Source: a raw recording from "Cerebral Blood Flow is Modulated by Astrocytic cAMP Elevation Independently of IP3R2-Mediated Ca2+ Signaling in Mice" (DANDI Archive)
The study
Astrocytes wrap the brain's blood vessels. The authors ask whether raising astrocyte cAMP changes vessel diameter, and whether this needs calcium release through the IP3 receptor type 2. They use bPAC, an enzyme that makes cAMP under blue light, in mouse cortical astrocytes.

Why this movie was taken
It is one of many recordings, from the comparison group for the bPAC mice. Male, 12 weeks, ketamine-xylazine anaesthesia; the strain field names an Itpr2 mutant line, but the individual genotype is unclear. Somatosensory cortex is seen from above with a one-photon macroscope. Albumin-mScarlet labels plasma, so surface vessels are bright. Left: fluorescence. Right: smoothed change from the first 18 s, -5% (black) to +5% (white), mid-grey none. Bright lines along both walls mean widening, dark lines narrowing; one of each means movement. Blue light 18.9-19.9 s; dimming of all vessels then is camera leak. The clip runs 0-119.2 s, 150 frames, each averaging 4 raw frames (5 per s), an excerpt of 1600. Small sideways shifts were corrected and broad brightness changes divided out; slow, even brightening can be bleaching of the background. Scale not recorded; not chosen for its content.

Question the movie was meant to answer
Does vessel diameter or brightness change after blue light in a control mouse, and if so where and when?

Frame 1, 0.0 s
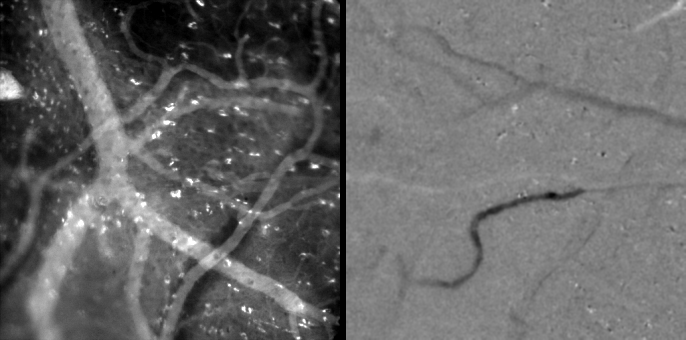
Blood is crossing the cortical surface through arterioles, whose smooth muscle sets their calibre, and through veins, which drain it and change width more passively. The broad converging trunk is probably a vein, and the slimmer, even-width vessels crossing it are probably arterioles. Albumin-mScarlet fills the plasma, while red cells exclude it, so lumen brightness depends on blood composition as well as width. Astrocyte endfeet wrap vessels within the cortex but are unlabelled here.

In bPAC mice, blue light should raise astrocyte cAMP, which might change vessel tone by way of signals to the muscle. This comparison animal tests what light, warming, anaesthesia and spontaneous vasomotion do without that drive.

Before the light, the trunk is at its baseline calibre, while faint dark lines along parts of the lower-right arteriole suggest it is very slightly narrower, by well under 1%, than its average over the first 18 s. The fine vessels are less steady still. One thin, winding vessel is dark across its whole width, so it holds less labelled plasma now than on average over the first 18 s, and a fainter, blurred branching one does too. Both cut across the pial pattern, so they may be meningeal vessels lying above it. Passing clusters of red cells or sluggish flow could explain the dimming. Narrowing is possible, but wall lines cannot be resolved in vessels this thin.

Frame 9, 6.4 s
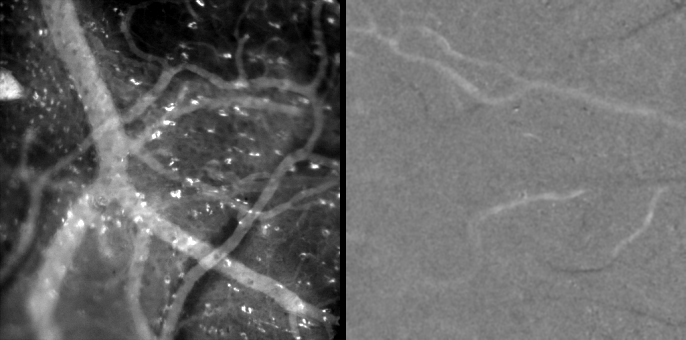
The thin vessels are carrying alternating segments of plasma-rich and red-cell-rich blood, while the main vessels hold their calibre. The winding vessel's dark segment moves along it: at 4.8 s its far end and bend are dark, by 5.6 s these have cleared and only the stretch beside the junction is dark, and by 6.4 s the whole vessel is brighter than baseline. Passing blood explains this better than local narrowing, and it suggests flow toward the junction.

A third, finer vessel beside the lower-right arteriole behaves similarly. It dims around 3-5 s, then brightens first near the arteriole and last at its opposite end, so its blood probably moves away from the arteriole. The blurred branching vessel has also gone from dim to bright, with weak swings between.

At 0.8 s the winding vessel is dark while the through vessel it joins is bright, as expected if red cells are shared unevenly between two routes somewhere upstream, although that branch point is not visible. Such uneven sharing at dividing branches is known from microchannel networks (PMC6941945).

The trunk and arterioles still show no sustained paired wall lines. All this precedes the blue light, so similar flicker afterwards would not by itself indicate a response.

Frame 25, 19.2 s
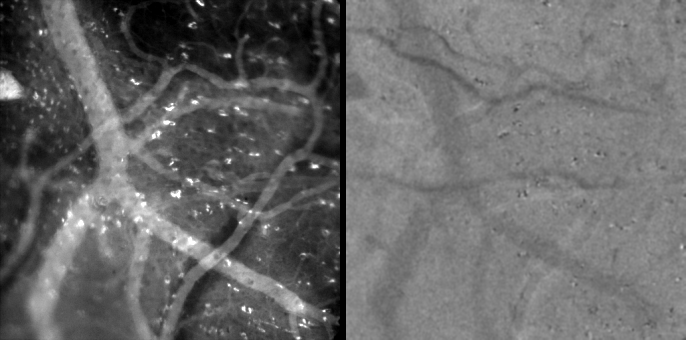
The arterioles are making small spontaneous calibre adjustments as their muscle tone drifts. Between about 9 and 11 s, faint bright wall lines edge parts of the upper arteriole that crosses the trunk and of the lower-right one, and they widen by about 1%. At 16.8 s thin dark lines run along both walls of the upper arteriole, and fainter ones mark the lower one; every arteriole stretch is then narrower, by about 1-3%, while the trunk keeps its width. Movement or refocusing of the whole field would not spare the trunk, so shared muscle tone is the likelier cause. The narrowing precedes the blue light and is already easing at 18.4 s, so light cannot have caused it.

The thin vessels keep exchanging plasma and red cells. The winding vessel is dark at its far end and bend at 8.0 s and only beside the junction at 8.8 s, again as expected of flow toward the junction, then plasma-rich from 10.4 to 16.8 s.

At 19.2 s the blue light is on, and the trunk and its branches dim across their full width without wall lines, as expected from camera leak and not constriction. The blurred branching vessel darkens more than the far brighter trunk, so its ordinary flicker probably adds to the leak. With the pulse barely over, any calibre response remains untested.

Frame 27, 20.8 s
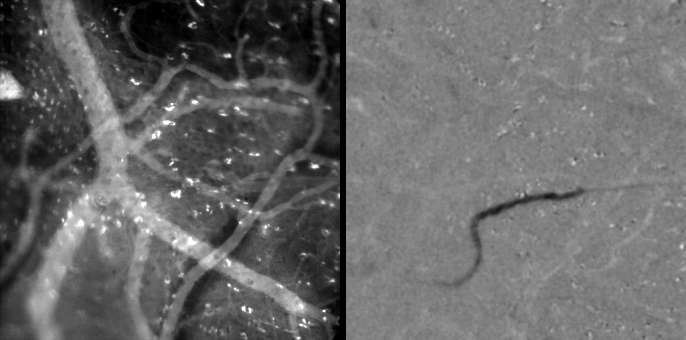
The trunk and its branches regain their brightness, mostly by 20.0 s and fully by 20.8 s, as the blue light ends. This rapid recovery without wall lines supports camera leak rather than a vascular response. The arterioles' narrowing from just before the pulse has reversed, and at 20.8 s they are on average within about 1% of baseline, so about a second after illumination neither they nor the trunk show a calibre change larger than the spontaneous ones. Slower muscle responses remain possible.

The thin vessels are still exchanging plasma and red cells. In the blurred branching vessel, one arm is recovering at 20.0 s while the other arm and the stem stay dark, and then the whole vessel nears baseline. The winding vessel, inconspicuous at 19.2 s, loses labelled plasma at its far end and bend at 20.0 s, and by 20.8 s its darkest stretch lies beside the junction, where the change stops abruptly. A passing red-cell-rich column explains this, moving toward the junction as columns did before the light. The winding vessel was similarly dark before the light, so its timing here is probably coincidental.

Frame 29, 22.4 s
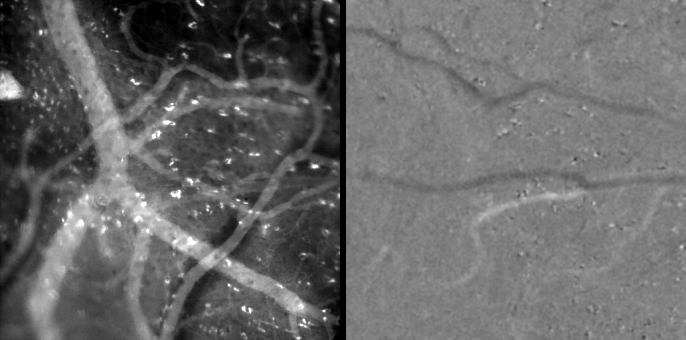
The winding vessel is clearing its red-cell-rich column and refilling with plasma. At 21.6 s its far end is already brighter than baseline while darkness persists beside the junction, and by 22.4 s its whole visible length is plasma-rich. Both the front and the tail of this column therefore moved toward the junction, the same direction as before the light. A thin dark streak continues beyond the junction at 21.6 s, as expected if two laminar streams merge side by side with little mixing. This looks like a converging, venule-like junction.

The through vessel meeting it is dark on both sides of the junction at 22.4 s, while the winding vessel is bright, and the blurred branching vessel flips from bright to dark. These opposing changes argue against camera leak or coordinated constriction. The trunk and arterioles show no sustained paired wall lines, and their widths are close to baseline, so no calibre response is detectable about 2.5 s after the light.

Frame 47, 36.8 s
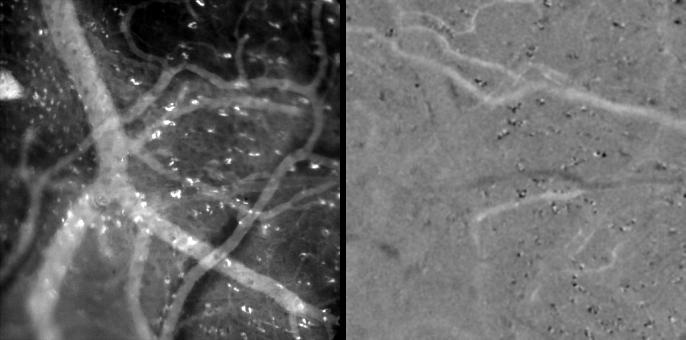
The arterioles are probably relaxing slightly: at 36.8 s, faint, patchy bright lines edge both walls at the bend of the upper arteriole and along parts of the lower-right one, and most stretches are about 1% wider than at 32 s. This hint of widening, about 17 s after the light, resembles that seen near 10 s, so spontaneous drift in muscle tone is the simplest explanation; at the bend, slight displacement could contribute. The trunk behaves differently. Its lumen has begun to brighten, by about 0.3%, while short dark marks edge its lower part on both sides. That could be a slight narrowing of about 1% or less, but it developed gradually without a step at the light, so background bleaching or refocusing is at least as likely.

The thin vessels keep exchanging plasma and red cells without a common rhythm. The winding vessel fades almost to baseline at 27.2 s, then stays plasma-rich. Its brightness continues beyond the junction at 29.6 and 32.0 s, when the through vessel's other limb is near baseline, but gives way to a weak dark streak at 36.8 s, when that limb is dark. The shared limb thus reflects both inputs, supporting a converging, venule-like junction. The blurred branching vessel alternates repeatedly before turning strongly plasma-rich at 36.8 s, so this is probably continuing flicker rather than a light response.

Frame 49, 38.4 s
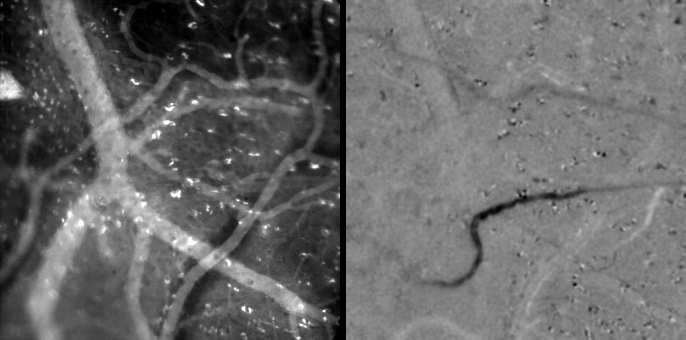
The winding vessel is taking in a new red-cell-rich column, again moving toward the junction. At 36.8 s its stretch beside the junction is plasma-rich. By 37.6 s its far end and bend are dark while the junction end is near baseline, and by 38.4 s darkness fills its visible length, with a thin, weak streak continuing into the shared limb. This ordered advance strengthens the case for flow into a converging junction, with streams merging side by side. Constriction would not readily explain the streak.

The finer vessel beside the lower-right arteriole carries a plasma-rich segment progressively toward the same shared limb, so it is probably another tributary. Meanwhile the blurred branching vessel fades from plasma-rich to slightly dark, confirming that its brightness at 36.8 s was transient.

Faint wall lines persist at the upper arteriole's bend and along the lower-right arteriole, so slight relaxation remains possible, while the trunk keeps its short dark marks and has not widened. Nothing here requires a light response.

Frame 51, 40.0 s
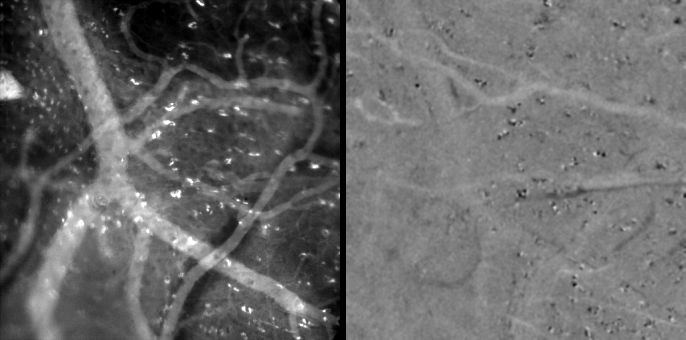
The winding vessel is clearing its red-cell-rich column, and the column's tail leaves in the same direction as its front arrived. By 39.2 s the far end and bend are recovering while the stretch beside the junction stays very dark; by 40.0 s a weaker remnant persists mainly there. With both edges moving toward the junction, passing blood explains the darkness better than constriction.

Beyond the junction, the shared limb now carries a thin dark stream alongside a broader plasma-rich one continuous with the through vessel. This is the clearest view yet of two inputs merging with little mixing, as expected of laminar flow in a converging venule. In the finer tributary, a red-cell-rich segment has replaced the plasma-rich one and moves toward the same limb. The blurred branching vessel deepens slightly, then turns plasma-rich by 40.0 s.

The arterioles' faint wall lines have largely faded, and most stretches have narrowed by about 1-3% since 36.8 s, so any relaxation was brief and probably spontaneous. The trunk keeps its short dark marks without widening about 20 s after the light.

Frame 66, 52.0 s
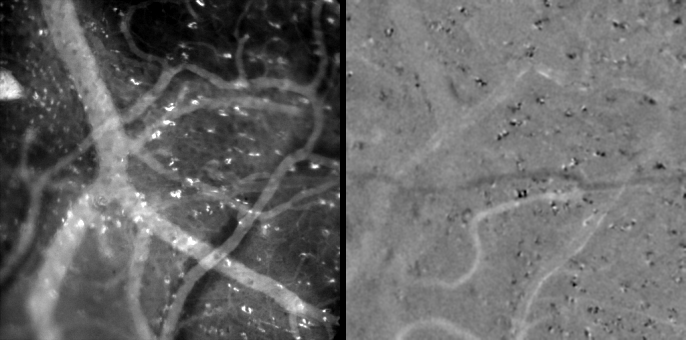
The arterioles are probably relaxing again, more clearly than near 36 s. Faint bright wall lines return at the upper arteriole's bend and along the lower-right arteriole by 46.4 s, then strengthen; by 52.0 s they extend along much of both, and most stretches measure about 1-2% wider than baseline. One edge dominates in places on the lower-right arteriole, so slight displacement may contribute. Smooth muscle tone drifting over seconds, as before illumination, is the simplest explanation, because the separate stretches rise and fall together, although this recording alone cannot exclude a delayed light effect about 32 s afterwards. The trunk does not widen with them, as expected if the change is confined to muscular vessels.

The thin vessels flicker faster. The winding vessel is densely red-cell-rich at 44.0 s, and clears from its far end by 44.8 s while the junction stretch stays dark. At 48.0 s it has a plasma-rich junction end but a dark bend, and the dark segment reaches the junction by 48.8 s, consistent with flow toward it. The through vessel is plasma-rich during most of these columns, but at 52.0 s it and the shared limb are dark while the winding vessel is plasma-rich. Their blood composition tends to change in opposite directions, as it would if they divide a common red-cell supply upstream.

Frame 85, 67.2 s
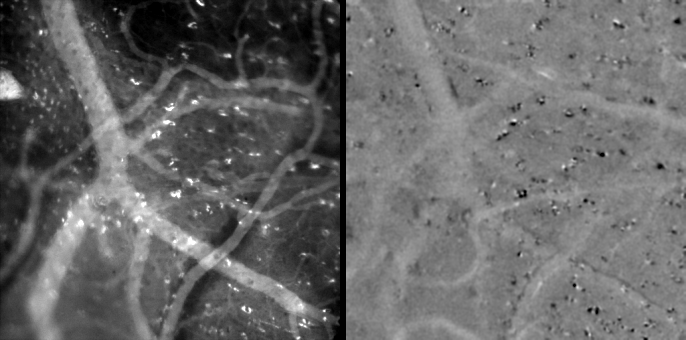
The arterioles' relaxation is waxing and waning rather than building. The wall lines seen at 52.0 s fade by 54.4-56.8 s, partly return along the upper arteriole and more clearly along the lower-right one at 62.4 s, then weaken again; widths swing by about 1-2%. Smooth muscle tone drifting up and down fits this better than a sustained dilation, and separate arteriole stretches change together while the trunk does not follow. The trunk's lumen has brightened slowly and steadily, by about 0.6% by 67.2 s, while dark marks persist along parts of its edges. Relative background bleaching is therefore likelier than widening, and a slight narrowing of about 1% cannot be excluded.

The fine vessels keep exchanging plasma and red cells. The winding vessel's bend fades by 56.8 s while its junction end stays plasma-rich, as expected of flow toward the junction; it nears baseline at 62.4 s, refills strongly by 64.8 s, then fades. The finer tributary instead goes red-cell-rich, plasma-rich at 59.2 s, then red-cell-rich again from about 60 to 65 s. The blurred branching vessel stays mostly plasma-rich from 56.8 to 62.4 s, then dips slightly below baseline at 63.2-64.0 s before recovering.

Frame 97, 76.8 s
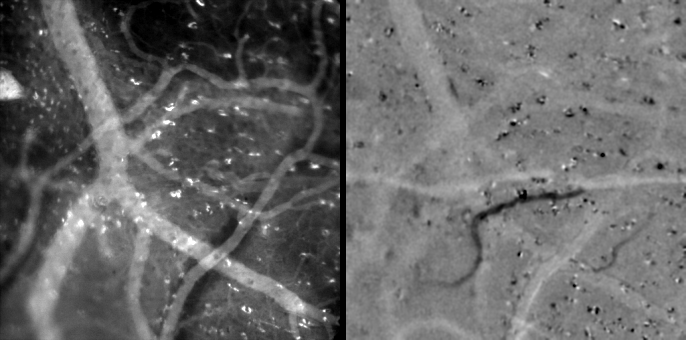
The winding vessel swaps plasma-rich blood for a dense red-cell-rich column that arrives from its far end. It is strongly plasma-rich at 68.8 s, hovers near baseline from 70.4 to 75.2 s apart from a plasma-rich segment at 72-73 s, and at 76.0 s is dark from far end to bend while its junction stretch is still near baseline. By 76.8 s its whole visible length is dark, so the column again moves toward the junction. The through vessel and shared limb stay plasma-rich alongside it, the opposite change, and the darkness stops at the junction. A column just arriving there, or diluted by the through vessel's larger stream, would explain this.

The blurred branching vessel alternates again: strongly plasma-rich at 69.6 s, it empties at 70.4 s with its arms dark before the far part of its stem, then brightens and nears baseline at 76.8 s.

The lower-right arteriole is brighter, with a bright edge stronger along one side, but it is not wider than baseline at 76.8 s; its upper stretch is slightly narrower. More labelled plasma relative to a bleaching background, or slight displacement, explains the brightness better than relaxation. The trunk keeps brightening across its width without bright wall lines, so no venous widening is evident nearly a minute after the light.

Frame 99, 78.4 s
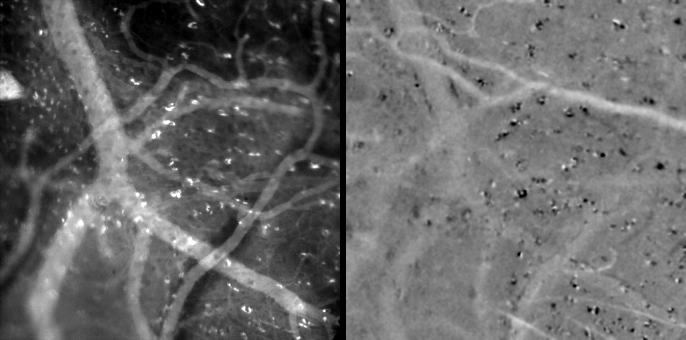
The winding vessel is flushing out its red-cell-rich column, tail last at the junction. Its far end and bend have mostly recovered by 77.6 s while the stretch beside the junction stays dark, and by 78.4 s the whole vessel is near baseline. Front and tail of this column thus both moved toward the junction. The through vessel and shared limb lose much of their extra plasma by 78.4 s, and in the finer tributary a red-cell-rich segment moves out toward that limb, with plasma-rich blood behind it.

The blurred branching vessel turns plasma-rich, one arm ahead of its stem: that arm is bright at 77.6 s, and by 78.4 s the stem is strongly bright while the arm's far end fades. As in earlier episodes, an arm leads the stem, so it is probably also a converging venule.

The lower-right arteriole's edge lines weaken to a faint, broad brightness, and its calibre is at or slightly below baseline, so no relaxation is under way. The trunk still shows no paired bright lines.

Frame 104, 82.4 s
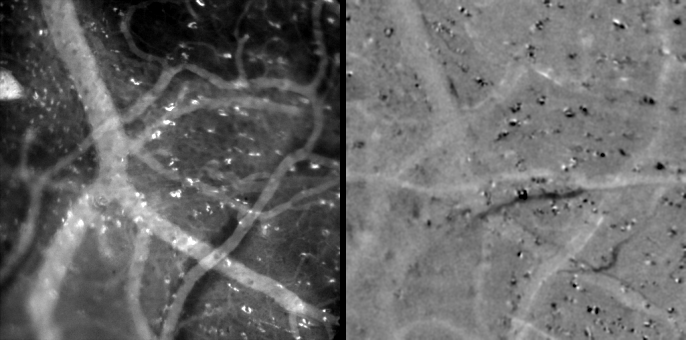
The winding vessel passes a plasma-rich segment and then a dense red-cell-rich column toward the junction, in the clearest sequence yet. Its far end and bend brighten at 80.0 s, and its junction stretch at 80.8 s. Darkness then fills its far end and bend and tapers toward the junction at 81.6 s, and remains only beside the junction at 82.4 s, after the bend has cleared. The through vessel and shared limb stay plasma-rich, so the column probably merges into, or is diluted by, a larger stream. A constriction would be unlikely to clear from the far end like this.

The finer tributary sends plasma-rich blood toward the shared limb by 79.2 s, and another plasma-rich segment gives way to red-cell-rich blood by 82.4 s. The blurred branching vessel dims, brightens again from 80.8 s and fades in its arms before its stem, supporting convergence there.

The arterioles are relaxing together. From about 80 s both the upper and the lower-right arteriole widen, by about 1-2% on average by 82.4 s, with the lower-right one brightest in one short stretch, while the trunk does not widen. The trunk's different behaviour makes muscle tone a better explanation than a shift of the whole field, and the size matches earlier swings.

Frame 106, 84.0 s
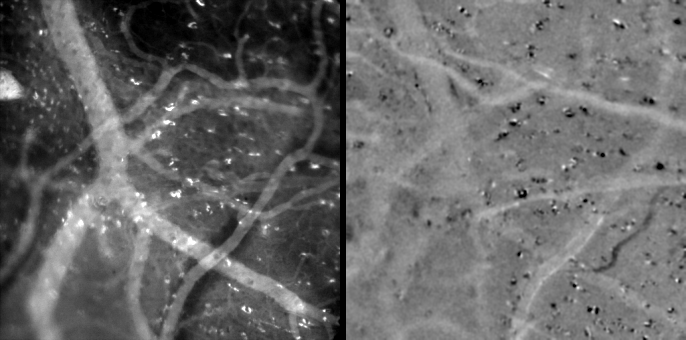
The arterioles reach one of their widest phases: at 83.2-84.0 s every measured stretch is wider than baseline, by about 0.5-1.5% along the lower-right arteriole and upper vessel and more near the upper one's bend, where displacement adds. Bright wall-like lines mark the lower-right one, stronger along one side. The trunk shows no paired bright lines and does not widen. About 64 s after the light, this resembles the earlier relaxations near 37 and 51 s, so drifting muscle tone is the simplest cause.

The blurred branching vessel refills with plasma in the order expected of a converging venule. At 83.2 s it is only faintly bright, and by 84.0 s both arms and the stem are strongly plasma-rich.

The winding vessel clears the last of its red-cell-rich column beside the junction by 83.2 s. At 84.0 s its plasma-rich stream continues into the shared limb while the through vessel's other limb fades somewhat, so more of the limb's extra plasma probably now comes from the winding vessel. In the finer tributary, red-cell-rich blood extends progressively toward that same limb, consistent with the flow direction inferred before.

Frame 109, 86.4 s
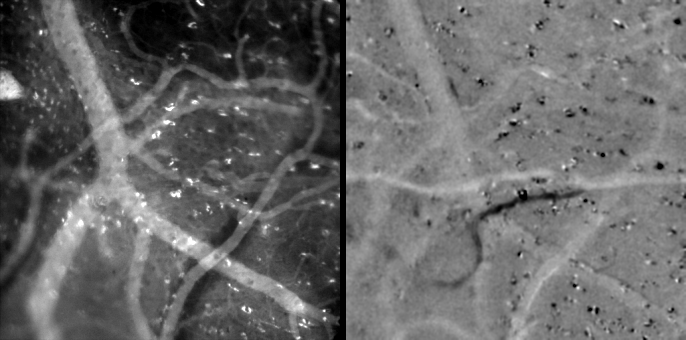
The winding vessel takes in another red-cell-rich column, front first toward the junction. At 84.0 s its junction stretch is plasma-rich; by 84.8 s its bend is slightly dark while that stretch is near baseline. Darkness extends toward the junction at 85.6 s and fills the visible length by 86.4 s, densest beyond the bend and tapering along one side of the shared limb. Over the same interval the through vessel turns plasma-rich on both sides, so the two inputs again change in opposite directions, which favours separate streams over a shared constriction.

The blurred branching vessel empties its extra plasma in the expected order: its arms fade by 84.8 s while its stem stays bright, and all near baseline by 85.6 s. The finer tributary's red-cell-rich segment also clears.

The arterioles stay slightly wide, by about 1.5% on average, as the lower-right one's wall-like line softens into a faint, broad brightness. The trunk keeps brightening slowly across its width without paired bright lines. About 66 s after the light, the arteriolar change is still within the range of the spontaneous swings.

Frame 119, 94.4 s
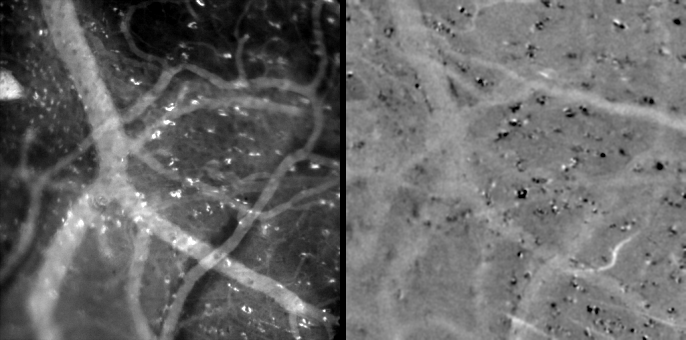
The winding vessel passes at least two more red-cell-rich columns toward the junction, with brief clearer gaps between them. The first lingers beside the junction at 88.0 s after the bend has largely cleared, and is mostly gone by 88.8 s. The vessel darkens again from its far end at 89.6 s, reaching the junction by 90.4 s. At 92.0 s darkness covers the far end and bend but fades before the junction, which it reaches by 92.8 s; the vessel is near baseline by 94.4 s. The through vessel is plasma-rich whenever the winding one is dark, and both are closer to baseline at 88.8 and 94.4 s. The same opposition ran through earlier episodes, so the two probably divide one red-cell supply somewhere upstream.

The blurred branching vessel alternates too; at 94.4 s its stem is plasma-rich while its arms are fainter, consistent with convergence. The finer tributary beside the lower-right arteriole moves a plasma-rich segment outward to the shared limb between 88.8 and 90.4 s, and at 94.4 s another fills it sharply, brightest at the arteriole end and not yet at the limb, so its flow is toward the limb.

That arteriole's one-sided wall line at 88.0 s softens to faint, broad brightness, and the trunk shows no paired bright lines. No sustained calibre change is evident.

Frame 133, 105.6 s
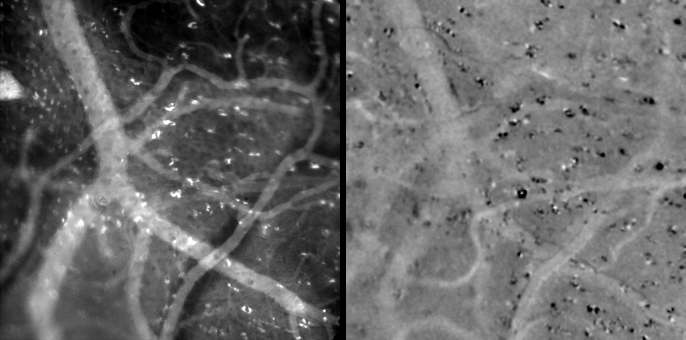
The arterioles tighten and then recover, about 77-84 s after the light. Around 98 s thin dark lines run along parts of both, and the lower-right one narrows to about 1-2% below baseline; by 103 s their average width is back about 1% above it. At 105.6 s the lower-right one is broadly brighter with patchy edge lines, but its width is close to baseline. The trunk does not follow these swings, so drifting muscle tone is the likeliest cause, as for the narrowing before the light.

The fine vessels keep exchanging plasma and red cells. At 96.0 s the winding vessel is red-cell-rich only between bend and junction, as when earlier columns cleared, while the through vessel and shared limb are plasma-rich. It is near baseline at 98.4 s, plasma-rich beside the junction at 100.0 s and again at 103.2 s, then plasma-rich from its far end into the shared limb at 105.6 s.

In the blurred branching vessel, one arm is faintly plasma-rich at 101.6 s while another has a short red-cell-rich segment. A faint dark stream along the stem's adjoining side suggests the two inputs run side by side. The first arm and stem brighten strongly at 104.0 s and fade by 105.6 s, supporting convergence. The finer tributary beside the lower-right arteriole flips to red-cell-rich at 96.0 s, nearest the arteriole first, then refills in the same direction.

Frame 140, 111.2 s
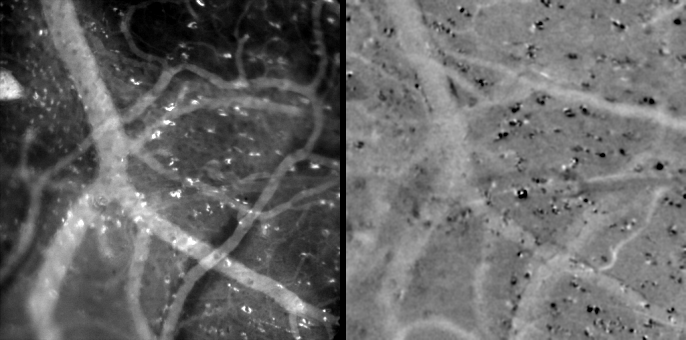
The winding vessel empties its extra plasma toward the junction. Its bend-to-junction stretch is strongly plasma-rich at 106.4 s, but only the junction end remains bright at 107.2 s and the vessel is near baseline by 108.8 s. By 111.2 s the through vessel brings red-cell-rich blood into the shared limb. A thin bright line along one side of that limb is also there at 108.8 s and coincides with a pial branch visible in the fluorescence, so it is probably that branch beneath rather than a merging stream; the finer tributary enters farther along.

The blurred branching vessel's arms and stem are plasma-rich at 110.4 s, then one arm fades while the other keeps the stem bright at 111.2 s. This is compatible with a converging venule. In the finer tributary beside the lower-right arteriole, brightness shifts from the end near the trunk at 107.2 s to the opposite end at 108.8 s, again toward the shared limb.

The arteriole's edge lines soften into broad brightness. Short dark marks edge the trunk, most persistent along one side, while its lumen stays about 1% brighter than baseline. They amount to an apparent narrowing of only 1-2% that built up gradually, so a response to the light about 91 s earlier is not established, and bleaching or refocusing may explain it.

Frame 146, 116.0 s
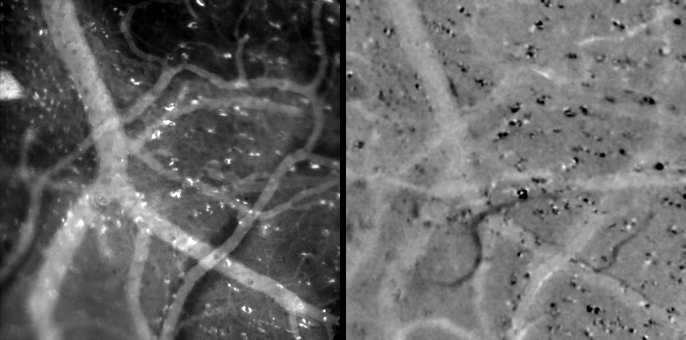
The winding vessel passes a plasma-rich segment and then a red-cell-rich column toward the junction. Its far end is faintly bright at 112.8 s, its whole length is bright at 113.6 s, and only the bend-to-junction stretch stays bright at 114.4 s, with a remnant by the junction at 115.2 s. By 116.0 s darkness runs from the far end past the bend and tapers near the junction, while the shared limb is plasma-rich.

In the finer tributary beside the lower-right arteriole, plasma-rich segments advance away from the trunk toward the shared limb twice, with red-cell-rich blood following from 115.2 s. The blurred branching vessel brightens in part of its arms at 113.6 s, then strongly throughout by 114.4 s, before fading.

The arterioles swing once more: the lower-right one is about 1-2% narrower than baseline near 112 s, with thin dark lines along its upper stretch, and has widened back by 116.0 s. Its bright edge is mainly one-sided, so slight displacement adds to the picture. The trunk does not widen; its dark mark along one side persists and deepens slightly by 116.0 s, so the small, gradual apparent narrowing continues about 96 s after the light, with bleaching or refocusing still a possible cause.

